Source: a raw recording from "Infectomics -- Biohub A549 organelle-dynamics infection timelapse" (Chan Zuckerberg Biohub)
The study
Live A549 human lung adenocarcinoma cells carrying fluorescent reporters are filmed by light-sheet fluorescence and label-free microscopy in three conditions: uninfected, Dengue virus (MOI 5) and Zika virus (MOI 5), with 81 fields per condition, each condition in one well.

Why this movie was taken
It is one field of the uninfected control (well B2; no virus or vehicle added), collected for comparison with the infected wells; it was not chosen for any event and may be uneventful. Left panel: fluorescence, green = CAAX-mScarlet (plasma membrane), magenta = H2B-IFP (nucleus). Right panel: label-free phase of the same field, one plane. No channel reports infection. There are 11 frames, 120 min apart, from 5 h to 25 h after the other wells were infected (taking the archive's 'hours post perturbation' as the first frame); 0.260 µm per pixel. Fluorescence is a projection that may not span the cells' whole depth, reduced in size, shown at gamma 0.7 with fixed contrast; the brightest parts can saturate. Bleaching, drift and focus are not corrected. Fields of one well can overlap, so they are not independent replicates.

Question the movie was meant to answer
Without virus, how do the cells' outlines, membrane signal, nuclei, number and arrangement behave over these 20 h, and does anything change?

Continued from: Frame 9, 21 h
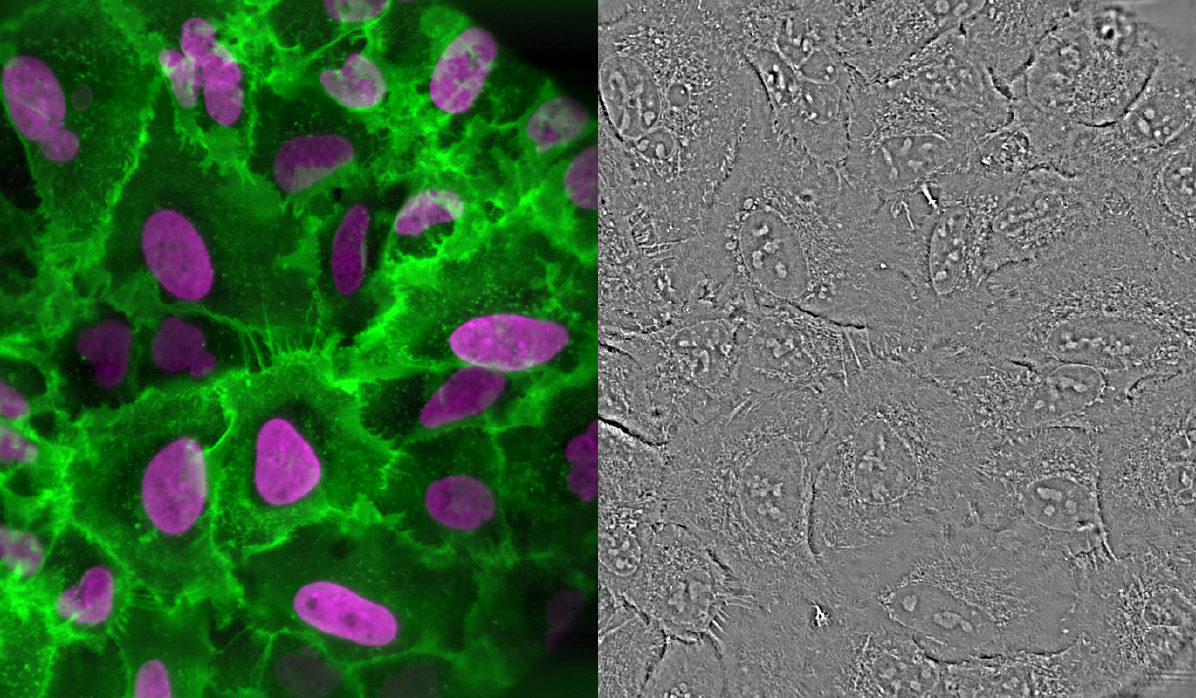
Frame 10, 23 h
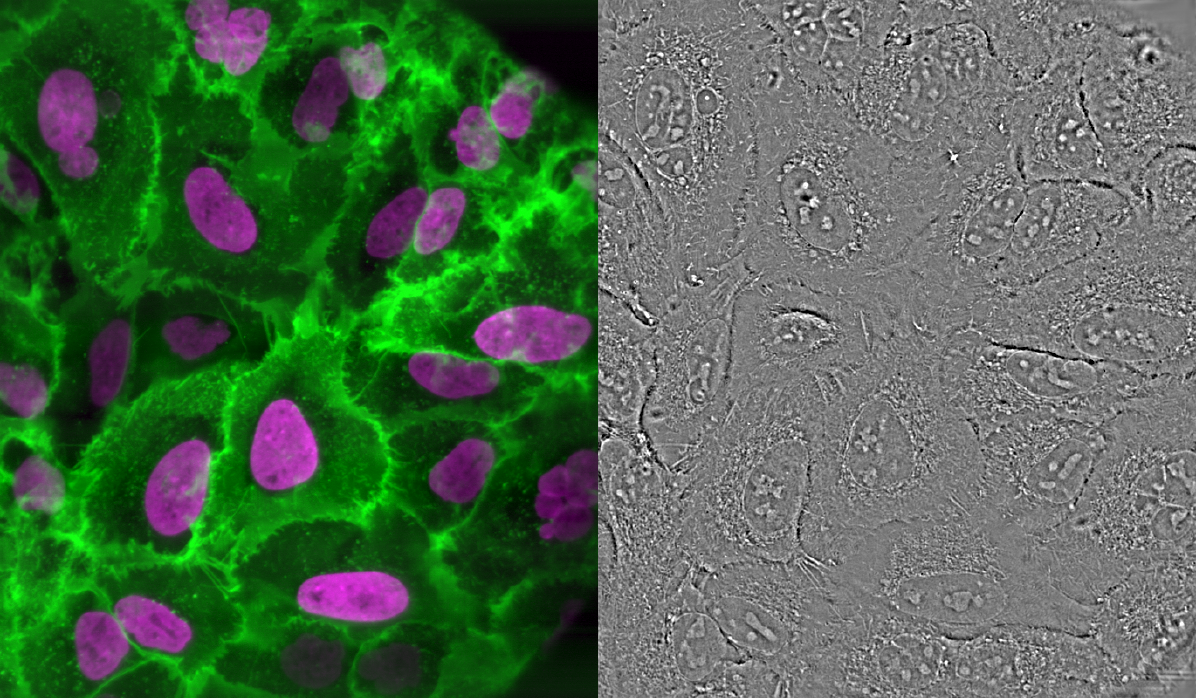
The sheet is now mainly sorting itself by migration, with the recent daughters separating and settling against new neighbours. The two central dim daughters have moved farther apart, from about 25 to 38 µm, and the lower one now presses its smooth nucleus against a right-hand neighbour's across a CAAX-mScarlet boundary, so sisters are not held together after cleavage.

At upper right, two small nuclei, one with a slight bud, flank a clear membrane boundary where one large nucleus lay nearby. This could be another missed division, or an edge neighbour that moved inward; a neighbour with similarly bright nucleoli was already close by. The lower-left pair probably came together by migration, since both nuclei were already in view.

The top cell has shifted outward with its lobes still clustered, which supports a lasting multilobed or multinucleated state. The second multilobed nucleus, at the right edge, has moved further into view. The right of the two faint nuclei left of centre remains lobed, and one daughter of the former anaphase cell is still notched, so nuclear smoothing lags well behind cleavage in some daughters.

Most strands at the central junction are gone, leaving a dense membrane-rich contact. No condensed mitotic chromatin or death is visible.

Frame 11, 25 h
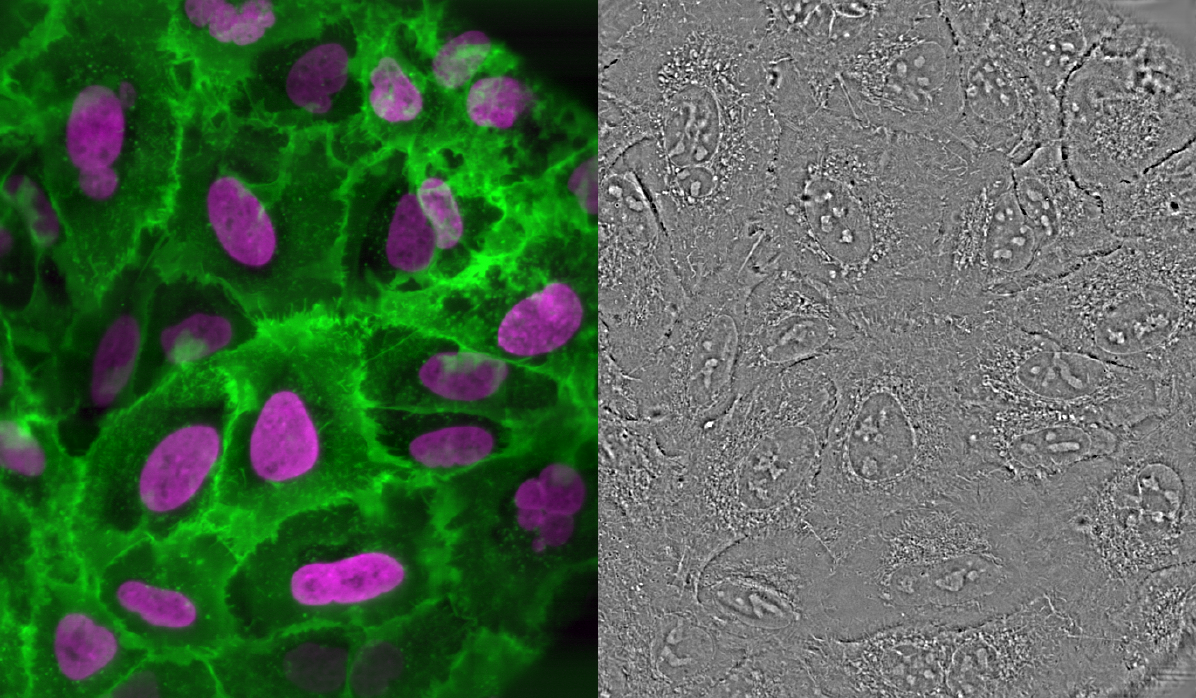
The cells remain motile interphase neighbours, closing the sheet while their nuclei bend in crowded bodies. A continuous CAAX-mScarlet boundary with short projections now separates the central cells, and the dense contact below has spread into a broad spiky rim, probably interdigitating or overlapping edges. The upper-right pair of nuclei remains side by side, about 15 µm apart as before, whereas the lower-left pair has parted. At the central dim daughter, the neighbour's narrowed nucleus now partly overlaps hers, suggesting one cell rides over the other.

The strong lower nucleus has gained a waist but is uncondensed, so deformation fits better than mitosis. The lobed nucleus left of centre is now smoother, so its delay was not permanent. The right-edge nucleus remains multilobed with nucleoli in a spread cell, which argues against apoptosis.

From about eleven nuclei at 5 h, about 27 are now visible, counting those cut by the field's edge, through division plus immigration, with no clear death. This uninfected baseline therefore already includes ruffling, retraction fibres and abnormal nuclei.

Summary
A549 cells build and remodel this sheet by coupling adhesion, protrusion and contraction to division. At 5 h, about eleven spread cells enclosed bare substrate. Through 11 h they crawled, exchanged contacts and left CAAX-mScarlet strands, probably retraction fibres, behind withdrawing edges. From 13 to 15 h, spreading and incoming cells closed gaps, and a pair of small nuclei at lower right suggested an unseen division.

At 17 h three cells appeared mitotic: they rounded or contracted around condensed H2B, one probably in anaphase. By 19 h two of these had been replaced by paired daughters, as had a central dim cell whose mitosis was missed. The top cell, whose nucleus had been lobed at 5–11 h and smooth at 13–15 h, instead flattened around a multilobed nucleus, suggesting slippage or failed cytokinesis. The central daughters regained smooth nuclei with nucleoli by 21 h, while others stayed notched or lobed for longer, and sisters then separated among new neighbours. By 25 h about 27 nuclei, including those cut by the edge, lay in a nearly closed sheet, through division plus immigration, with no clear death.

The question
The movie answers this partly. Without virus, the cells stay motile, proliferate and become crowded. Outlines change from spread shapes with free edges (5, 11 h) to closely fitted neighbours (21, 25 h); bare substrate falls from roughly a sixth of the field at 5 h to a few percent by 13 h. CAAX-mScarlet shifts from free edges to continuous contacts, but its overall level across the field stays nearly flat. Nuclei remain mostly smooth, but notches and lobes occur from 5 h onward, and mitotic chromatin is seen at 17 h. Number more than doubles, although immigration and missed divisions prevent a division rate. H2B signal drops in every trackable nucleus between 5 and 7 h, which fits bleaching, so reporter levels cannot be compared over time without correction. Two other uninfected fields of this well also show divisions and lobed nuclei; they may overlap this one and are not replicates. These fields show which changes can occur without infection, but not a virus effect.

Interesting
1. The top cell left mitosis with a clustered, roughly four-lobed nucleus (19–25 h). It kept about 1.3 times its pre-mitotic H2B signal at 19 h, whereas each daughter of the anaphase cell held about half, so the chromatin was not shared with a separate daughter. In RPE-1 cells, mitotic slippage but not cytokinesis failure gives widespread nuclear deformation (PMC13672370), so slippage is favoured, though not shown. Another multilobed nucleus entered at the right edge from 21 h, and multilobed nuclei are present at 5 h in other uninfected fields. Confidence is moderate to high for abnormal exit and low for mechanism. Test with 5-min volumetric imaging, lamin and tubulin labels, and DNA content.

2. Dense, rough, membrane-rich patches appear and vanish within hours, on cells and beyond their margins (5–15 h). One apparently shifted about 17 µm in 2 h independently of the adjacent cell, which favours a separate cell fragment or remnant for that one; others could be ruffles. If they are remnants, some cells may have died earlier. I am confident that they are transient and unsure of their identity. Test with faster volumes, an actin reporter, and actin or macropinocytosis inhibitors.

3. Probable divisions in this field fall between 13 and 21 h, with three probable mitoses at 17 h. Two other uninfected fields of the well show mitotic cells or apparent fresh daughters from 7 to 25 h, so chance is more likely than synchrony. Test with a FUCCI reporter and mitotic counts across independent wells, treating overlapping fields as one.

